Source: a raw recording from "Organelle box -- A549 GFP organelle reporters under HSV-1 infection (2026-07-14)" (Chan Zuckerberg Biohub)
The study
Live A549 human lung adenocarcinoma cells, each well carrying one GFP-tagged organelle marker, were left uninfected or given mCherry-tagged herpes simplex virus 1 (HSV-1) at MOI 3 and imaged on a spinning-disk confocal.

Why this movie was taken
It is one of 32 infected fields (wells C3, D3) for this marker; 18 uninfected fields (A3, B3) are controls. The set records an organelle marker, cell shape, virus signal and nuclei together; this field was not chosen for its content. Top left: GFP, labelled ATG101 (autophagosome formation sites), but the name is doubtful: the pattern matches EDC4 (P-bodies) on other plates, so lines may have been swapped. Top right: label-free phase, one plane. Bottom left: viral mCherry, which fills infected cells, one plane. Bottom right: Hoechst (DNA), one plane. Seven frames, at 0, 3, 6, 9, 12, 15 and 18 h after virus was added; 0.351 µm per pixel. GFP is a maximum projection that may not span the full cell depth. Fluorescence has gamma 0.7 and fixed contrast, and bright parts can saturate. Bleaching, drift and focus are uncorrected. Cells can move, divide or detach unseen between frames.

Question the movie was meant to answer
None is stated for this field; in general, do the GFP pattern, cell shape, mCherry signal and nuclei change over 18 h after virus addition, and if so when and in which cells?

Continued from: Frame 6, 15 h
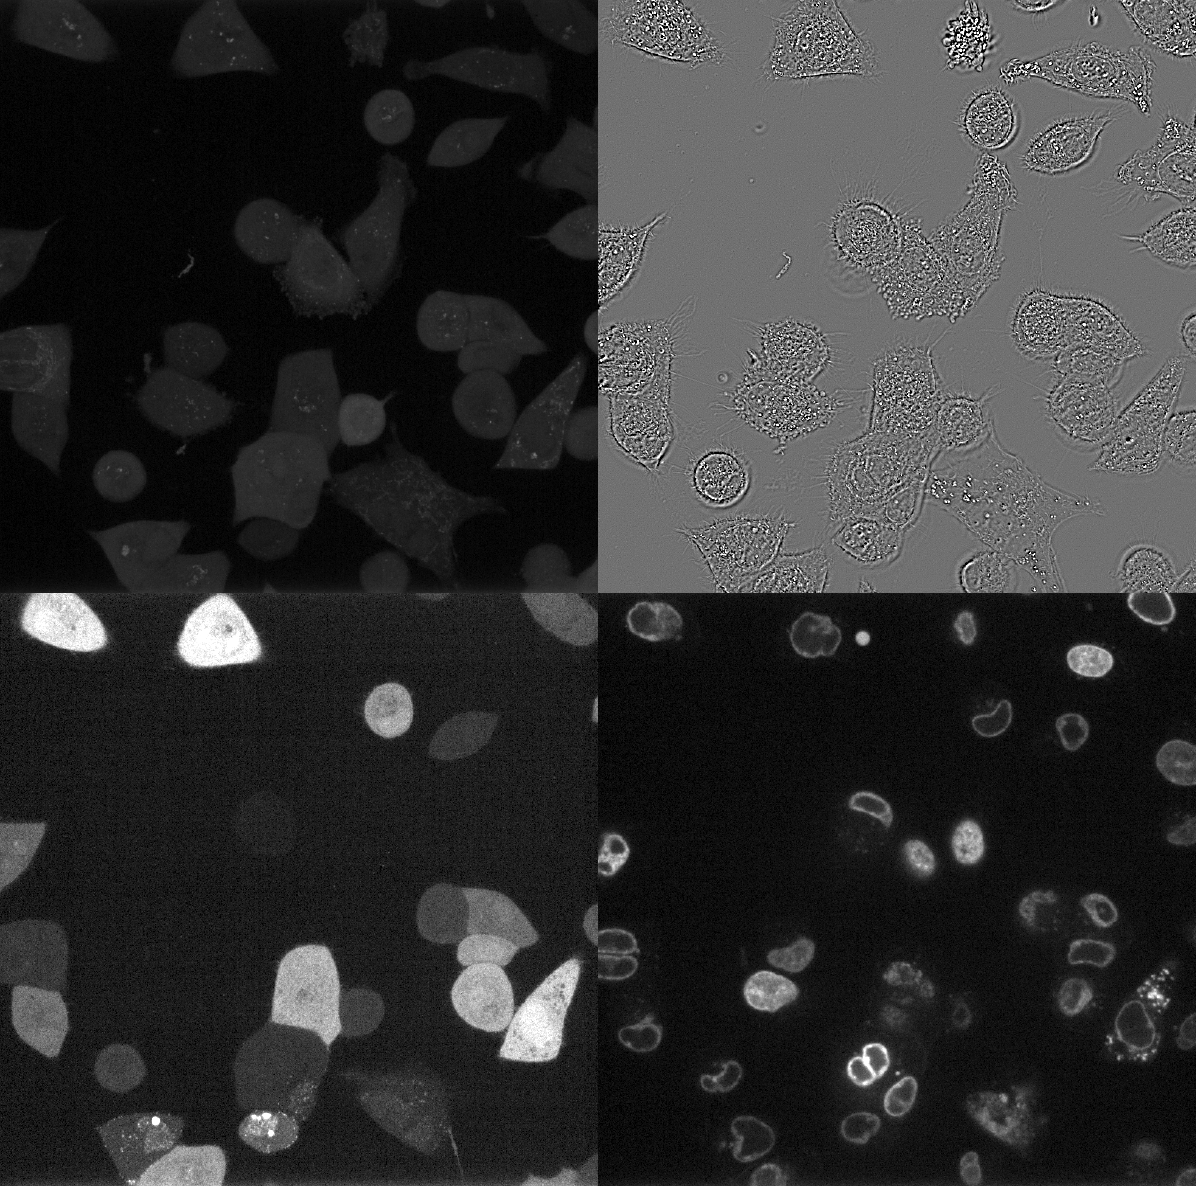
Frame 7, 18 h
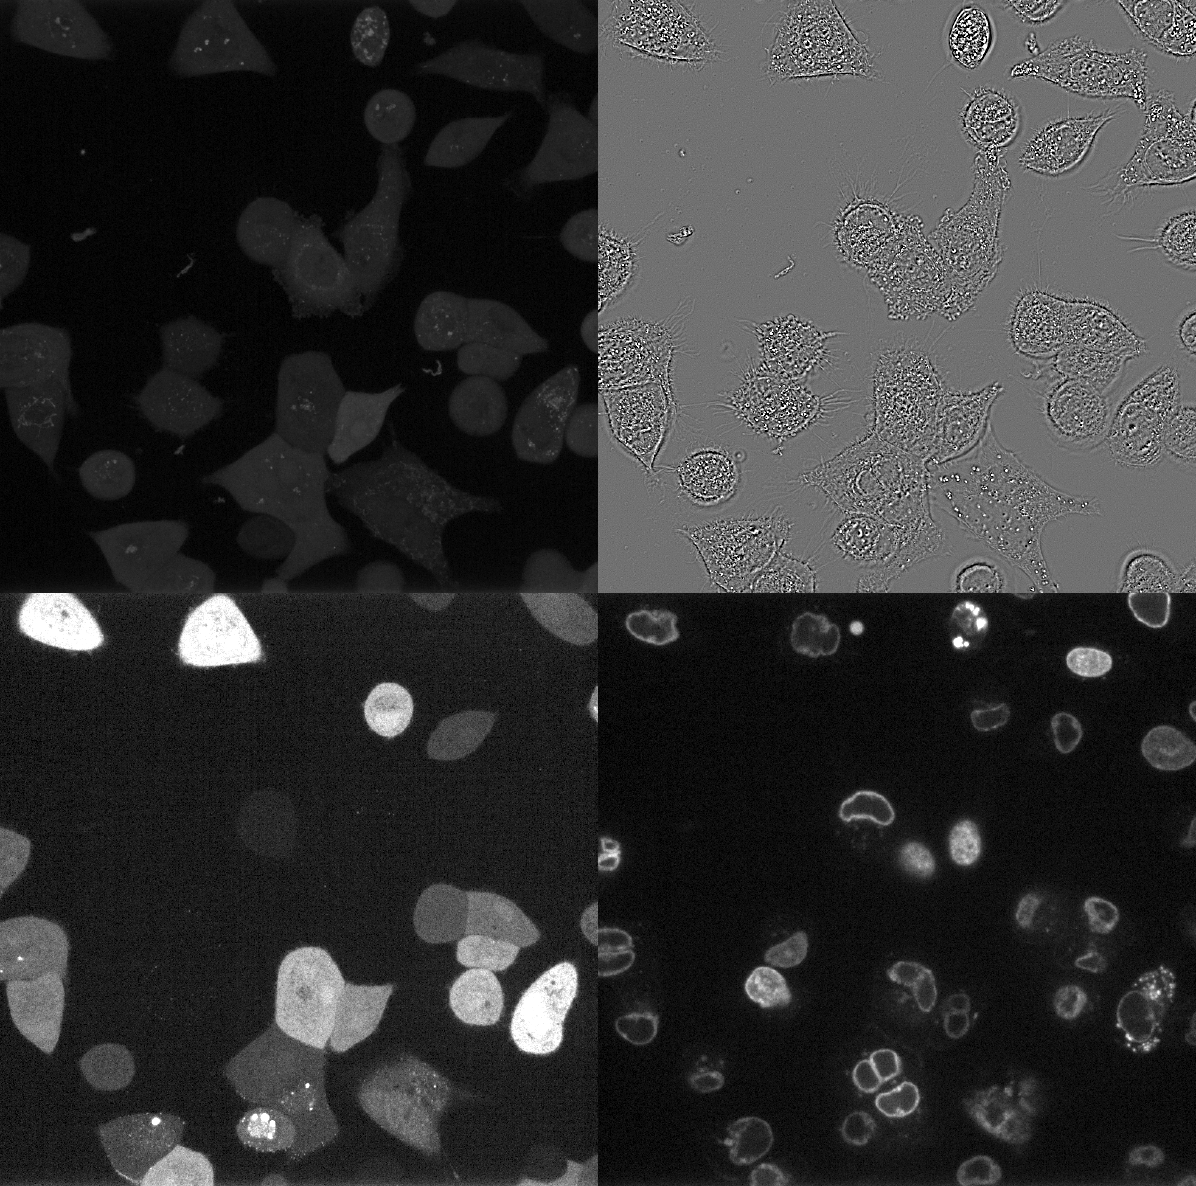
Late-starting infections keep advancing while the earliest infected cells stay attached and bright, so by 18 h the culture still spans every stage. The small round cell beside the central teardrop-shaped cell re-spreads into a wedge as its mCherry rises, and the broad multinucleate cell flattens again with swollen, hollow nuclei. Its third nucleus now sits against the pair, and GFP and mCherry are nearly level from the old broad cell into the former neighbour, whose GFP was only about half as bright at 12 h. That mixing makes fusion probable, without proving it. The left binucleate and large lower-right cells also brighten. Conversely, the granule-laden cell retracts into an oval while very bright.

The mCherry-negative top cell now looks apoptotic: it is compact and smooth, with its DNA in dense clumps and its GFP gathered into bright clumps too. Infection blocked before reporter expression is possible, as is unrelated death.

The round cell left of the central sheet has an expanded chromatin rim but hardly more mCherry, so nuclear remodelling need not be followed promptly by strong expression. GFP structures persist in many infected cells. In the cell below the binucleate one they now form a beaded, thread-like ring around the nucleus, while the binucleate cell's own threads have mostly given way to scattered dots, so these arrangements can be transient. Several central and left cells remain mCherry-negative with textured nuclei.

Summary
HSV-1 takes over each cell on its own schedule: viral DNA enters the nucleus, viral genes are expressed, and host chromatin and adhesion change. At 0 h the A549 cells were flat and mCherry-negative. By 3 h some had rounded without detectable mCherry, and by 6 h rounding was widespread while the first upper cell clearly expressed the reporter. Cell cover fell from about 60% to 32% of the field by 18 h, whereas uninfected fields filled to more than 90%. From 9 h more cells turned positive. Their nuclei developed dark interiors with Hoechst-stained rims, probably because viral replication compartments displaced host chromatin. Several rounded cells re-spread as mCherry rose: the upper cell by 6–9 h, the granule-laden cell by 9 h and the wedge-shaped cell by 18 h. Rounding is therefore not simply terminal, although some bright cells retracted again. GFP structures persisted in many infected cells, but some became fewer and larger and others formed threads around or near nuclei. By 18 h mCherry was widespread, but several cells remained negative with textured chromatin. One mCherry-negative cell had condensed, clumped DNA, consistent with apoptosis.

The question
The movie, read beside uninfected fields, answers most of it. mCherry clearly changes, first at 6 h in the upper cell, then in most cells by 15–18 h. Shape changes by 3 h and extensively by 6 h, often before visible mCherry; three uninfected fields stay flat and spread instead, so the rounding goes with the virus inoculum, though not necessarily with viral gene expression. Nuclei show voids at 6 h and clear rims from 9 h, mainly in cells that are positive or later become so, and such hollow nuclei are rare in the uninfected fields. Central cells that remain mCherry-negative keep textured nuclei and spread shapes at 15 and 18 h. The early drop in GFP puncta cannot be assigned to virus, because it also occurs in one uninfected well. The later thread-like networks, perinuclear rings and coarse clumps are a better candidate: threads appear in the teardrop cell at 9 h and in further cells by 15–18 h, while uninfected cells keep mostly separate dots. Threads would be unusual for compact P-bodies, but the tag's identity stays unresolved.

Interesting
Rounding often reverses as mCherry rises. Early adhesion loss, probably from viral activity, may be followed by renewed attachment. The sequence is clear, but its cause is uncertain. Denser imaging with an adhesion marker, UV-inactivated virus and mock inoculum would test it.

Nuclear remodelling can precede or outpace the reporter. The intensely stained pair hollowed by 12 h with barely detectable mCherry, and the round cell left of the central sheet had an expanded rim but little mCherry at 18 h. The reporter may be late, or weak in some infections. I am fairly confident of the uncoupling, less so of its cause; ICP4 and ICP8 staining, with and without a viral DNA polymerase inhibitor, would test it.

The broad cell probably fused with its neighbour. They were still separate at 12 h, the neighbour's GFP about half as bright; by 18 h the third nucleus lies beside the pair and GFP and mCherry are nearly level across both. Confidence is moderate to good, because overlap remains possible. Membrane labelling in three dimensions, or mixing cells carrying two cytoplasmic labels, would decide.

